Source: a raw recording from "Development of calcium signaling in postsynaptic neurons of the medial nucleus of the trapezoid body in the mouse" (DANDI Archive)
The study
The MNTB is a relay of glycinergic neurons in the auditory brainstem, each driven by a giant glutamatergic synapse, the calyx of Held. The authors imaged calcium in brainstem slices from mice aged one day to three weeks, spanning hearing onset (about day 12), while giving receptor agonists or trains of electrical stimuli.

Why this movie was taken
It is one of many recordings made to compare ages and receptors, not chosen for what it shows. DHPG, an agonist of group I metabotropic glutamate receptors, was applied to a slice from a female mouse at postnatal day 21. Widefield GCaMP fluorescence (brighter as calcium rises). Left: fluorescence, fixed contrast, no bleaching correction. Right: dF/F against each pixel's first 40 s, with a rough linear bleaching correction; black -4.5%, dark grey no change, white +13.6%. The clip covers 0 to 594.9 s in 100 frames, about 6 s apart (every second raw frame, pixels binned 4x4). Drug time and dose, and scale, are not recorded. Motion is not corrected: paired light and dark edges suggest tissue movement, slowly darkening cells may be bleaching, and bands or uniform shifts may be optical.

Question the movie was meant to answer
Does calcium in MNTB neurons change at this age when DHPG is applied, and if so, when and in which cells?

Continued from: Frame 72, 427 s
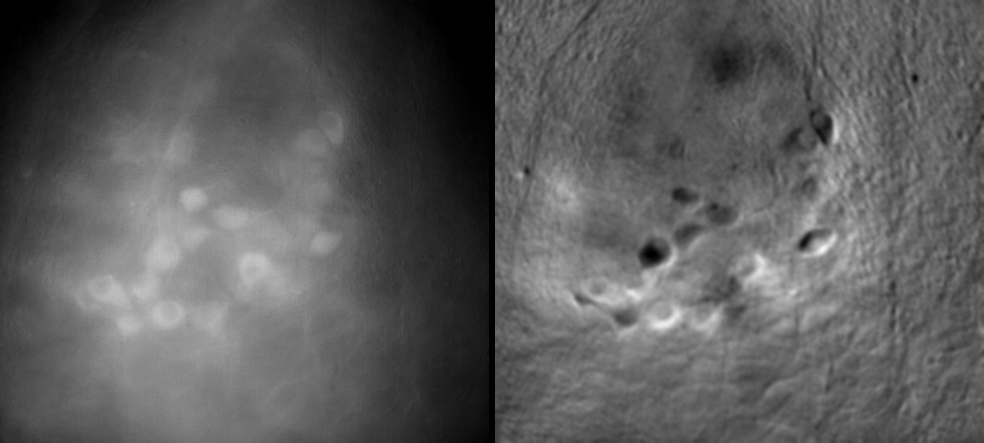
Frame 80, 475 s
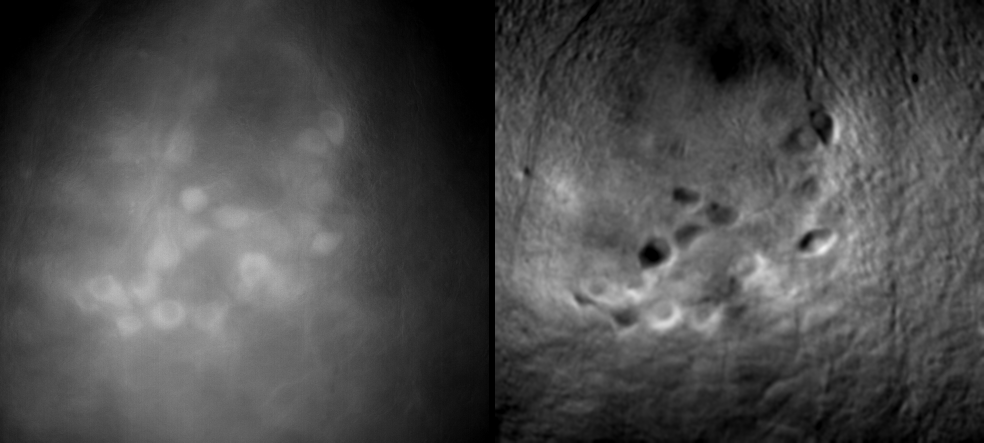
The principal neurons remain quiet from 427 to 475 s: no soma starts a new calcium rise, and the earlier responders keep the same contrast with their neighbours in every frame. Whatever supply drove the staggered rises between about 36 and 252 s has not restarted. Desensitised mGluRs, drug washout or an end to spontaneous firing could each explain this, and without a drug time the movie cannot separate them.

What remains in the responders now looks less like calcium. Their bright crescents lie on much the same side as the light rims of somata that never responded, as expected if the tissue has settled in a slightly displaced position. A small sustained elevation in the sharper soma of the pair is still possible.

The sudden dimming above and below the cluster at 475 s crosses labelled cells and empty tissue together, so it is optical rather than a fall in calcium.

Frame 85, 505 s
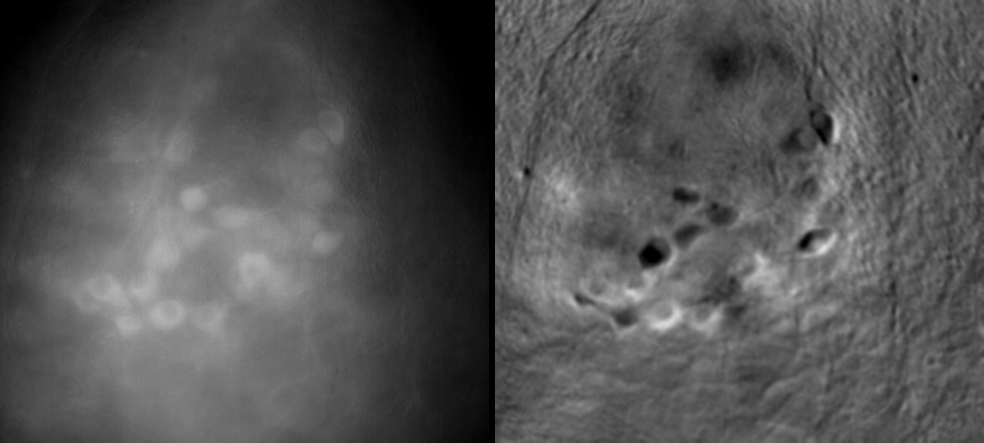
The principal neurons stay quiet from 475 to 505 s: no soma starts a calcium rise, and the earlier responders keep the same shape and contrast against adjacent tissue in every frame. The tissue around the cluster brightens by 481 s, dims partly at 493 s and recovers, in labelled cells and empty tissue alike, so the optical shift seen at 475 s has simply reversed.

The quiet has now lasted about four minutes since the gap soma, the last cell to respond, reached its plateau at about 258 s, so the activity looks like one limited episode of sequential recruitment rather than ongoing spontaneous firing or oscillation. That modestly favours a passing stimulus such as DHPG, although a spontaneous episode remains possible: in striatal slices, spontaneous mGluR5-dependent calcium transients can last up to about 200 s (PMC3893197).

The sharply focused somata that never responded may have little functional mGluR signalling at P21. They could also be unhealthy or too weakly reporting, and this recording contains no identified stimulus that would test whether they can still raise calcium.

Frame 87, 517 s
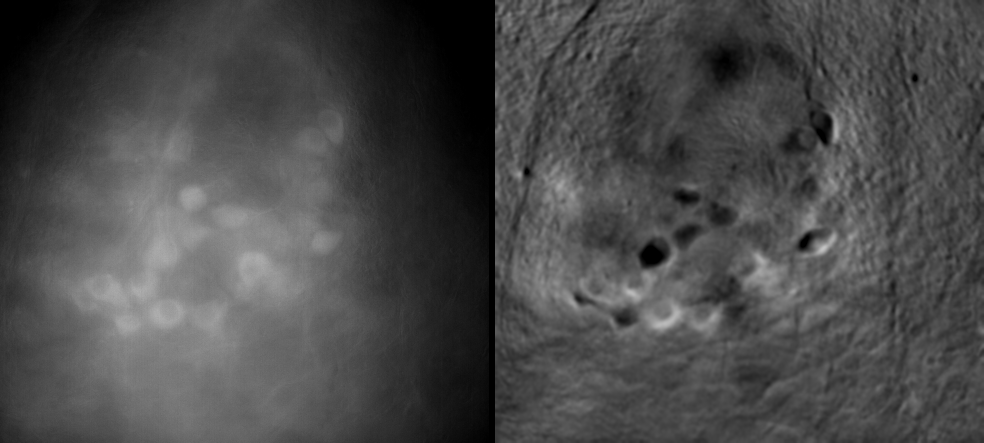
The principal neurons show no new calcium rise between 505 and 517 s. The sharper soma of the original pair, the gap soma and the ringed soma beside it all keep the same contrast with adjacent tissue, and the non-responders keep their dark interiors. The dimming above and below the cluster at 511 s partly reverses by 517 s, while the whole field, labelled cells and empty tissue alike, loses a further 1 to 2%, so both changes are optical or bleaching rather than a fall in calcium.

This quiet mainly rules out sustained release or entry like the pair's earlier response, in the cells that report well. With one frame about every 6 s, isolated spikes or brief store releases could rise and clear between frames, so the neurons are not necessarily electrically silent. Any calcium elevation remaining in the early responders is too steady to separate from the fixed edge pattern left by drift.

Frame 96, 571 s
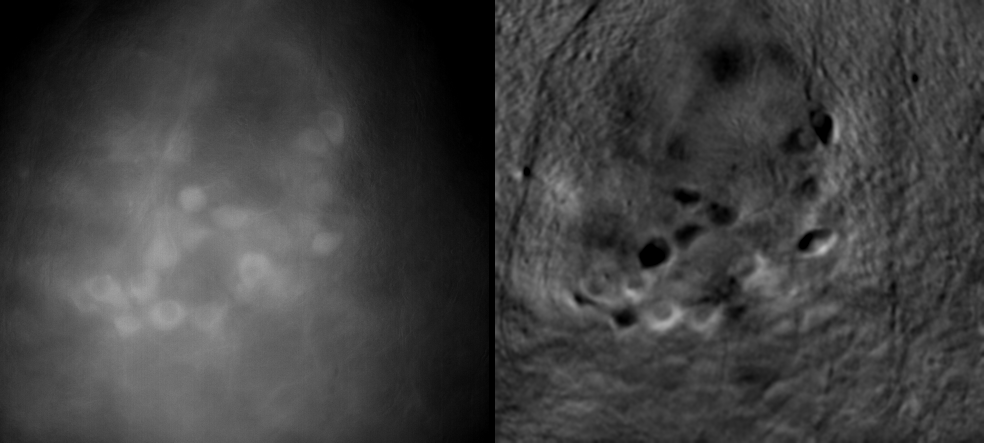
The principal neurons remain quiet from 517 to 571 s. No soma starts a calcium rise, and the bright crescents of the earlier responders keep their shape and contrast with adjacent tissue. The dimming at 571 s spans labelled cells and empty tissue alike, so it is optical and not a fall in calcium. Any remaining elevation would need release or entry to match pumping for minutes, so a fixed drift pattern is the simpler reading.

Raw fluorescence gives a limited clue to cell health. Several somata in the lower cluster keep a dimmer centre, as expected when GCaMP stays largely out of the nucleus, while a round, dF/F-dark non-responder is more evenly filled. In other GCaMP preparations, nuclear filling can accompany overexpression or poor health. Such cells may therefore be silent for reasons other than lost mGluR signalling, although out-of-focus light could also hide a nucleus.

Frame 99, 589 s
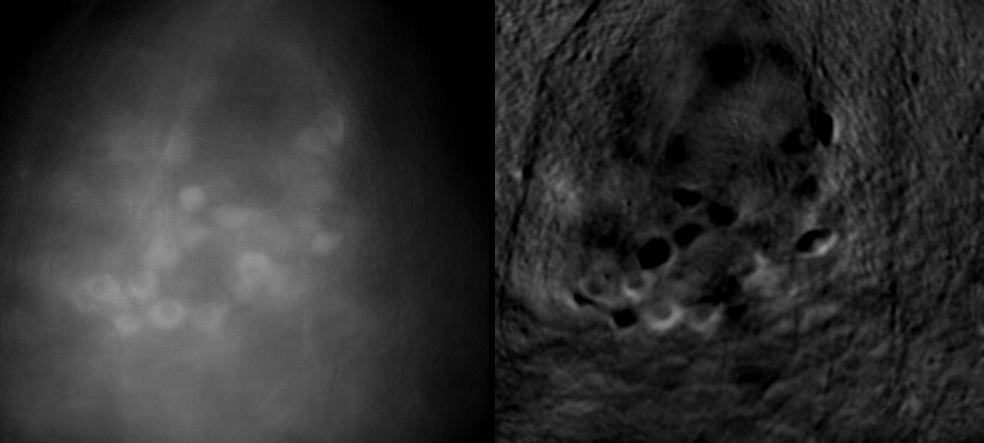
The principal neurons stay quiet from 571 to 589 s: no soma starts a calcium rise, and the early responders keep the same crescents and contrast with adjacent tissue. The darkening at 589 s reaches labelled cells and empty tissue together within one 6 s step, so it is optical rather than a shared fall in calcium.

Near the end of the recording, the clear calcium activity remains limited to a minority of cells, recruited in turn: the pair from 36 to 42 s, the third cell from about 72 s, the late responder from about 138 s after its flash at 102 s, and the gap soma with the blurred cell beside it from about 192 s. Most sharply focused somata never showed a whole-cell rise. If DHPG caused this episode, group I mGluRs can still raise somatic calcium at P21, but only in a minority of these neurons, with variable delay and duration. Without a drug time or a later test stimulus, spontaneous activity remains possible, and silent cells cannot be assumed to lack the receptors.

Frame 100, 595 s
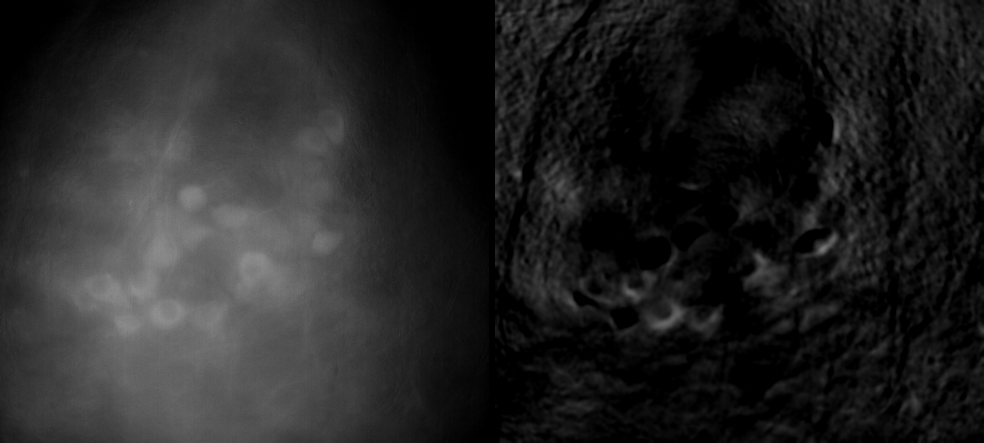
The principal neurons end the recording without a new calcium rise. Between 589 and 595 s the whole slice dims again, labelled somata and cell-free tissue together, so this continues the optical shift rather than showing neurons clearing calcium in concert. The early responders keep their crescents against the darker surroundings. Many non-responders now sit at or below the bottom of the dF/F range, where a small change in their calcium could not be seen.

The final state therefore adds no evidence of recovery or renewed signalling. A few neurons raised calcium in turn, each for minutes rather than seconds, and no clear rise followed for more than five minutes. That course would suit a passing mGluR drive through store release and entry, which then desensitised or washed out. Without a drug time, though, the link to DHPG remains a guess, and the fixed crescents cannot show whether the responders fully returned to rest.

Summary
MNTB principal neurons are calyx-driven glycinergic relays. DHPG can raise their calcium through Gq, IP3 and ER release, and can add entry by depolarising them. Here about six cells raised calcium one after another, each by roughly 6 to 13% relative to the surrounding tissue. A neighbouring pair stepped up between 36 and 42 s; the sharper soma peaked at about 96 to 108 s and declined over minutes. A dim soma beside the brightest one climbed from about 72 s to a peak at 102 s. A blurred cell beyond it flashed at 102 s, rose again from about 138 s and stayed raised from 174 s for minutes. In the gap toward the pair, a blurred cell rose from 192 to 228 s, and a compact soma climbed from about 192 s to a plateau at 258 s, fading after about 280 s. Such long responses suggest continued supply rather than one release. No convincing new rise followed. Most sharply focused somata never responded, and the darkening at 595 s is optical.

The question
Partly answered. Calcium does rise at P21, but in a minority: clearly in the pair, the third cell, the late responder and the gap soma, and probably in the blurred cell beside that soma. The best-focused bright somata show no whole-cell rise.

The movie cannot show that DHPG caused this. The drug time is unknown, the first rise begins around the end of the 40 s baseline, and there is no vehicle control or later test stimulus. In two other DHPG recordings of this set (one P21, one P7) the whole field brightened from about 140 to 150 s and dimmed again after about 330 s. If that marks drug delivery, and if the timing here was the same, the pair and third cell rose before the drug and only the later cells could be responding to it; both assumptions are guesses. Drift, focus change and bleaching hide small responses and make recovery after about 373 s unreadable.

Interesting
1. The responders were dim or blurred at rest, while the brightest somata stayed silent. High GCaMP expression may buffer calcium or mark unhealthy cells (calcium-loaded, GCaMP-filled neurons in injured cortical slices did not join evoked activity, PMC11232372), or bright cells may be a different subset. Low confidence, from few cells. Test: relate baseline fluorescence to responses across slices, then apply high potassium or glutamate.

2. Onsets were spread over about two and a half minutes, and the adjacent pair diverged after starting nearly together. Two other P21 DHPG recordings show no comparable sequence of single-cell rises. Cells may differ in mGluR signalling, store filling or clearance, or this may be a slow spontaneous episode. The staggering is fairly sure, its cause a guess. Test: timed DHPG with mGluR1 and mGluR5 blockers, store depletion, and tetrodotoxin to block firing.

3. Several somata, including the brightest and the sharper responder, look rounder or ringed later than at 0 s. This could mean swelling, or cytoplasmic signal outlining a dimmer nucleus, but focus drift is likelier. Low confidence. Test: two-photon stacks with a calcium-insensitive marker.

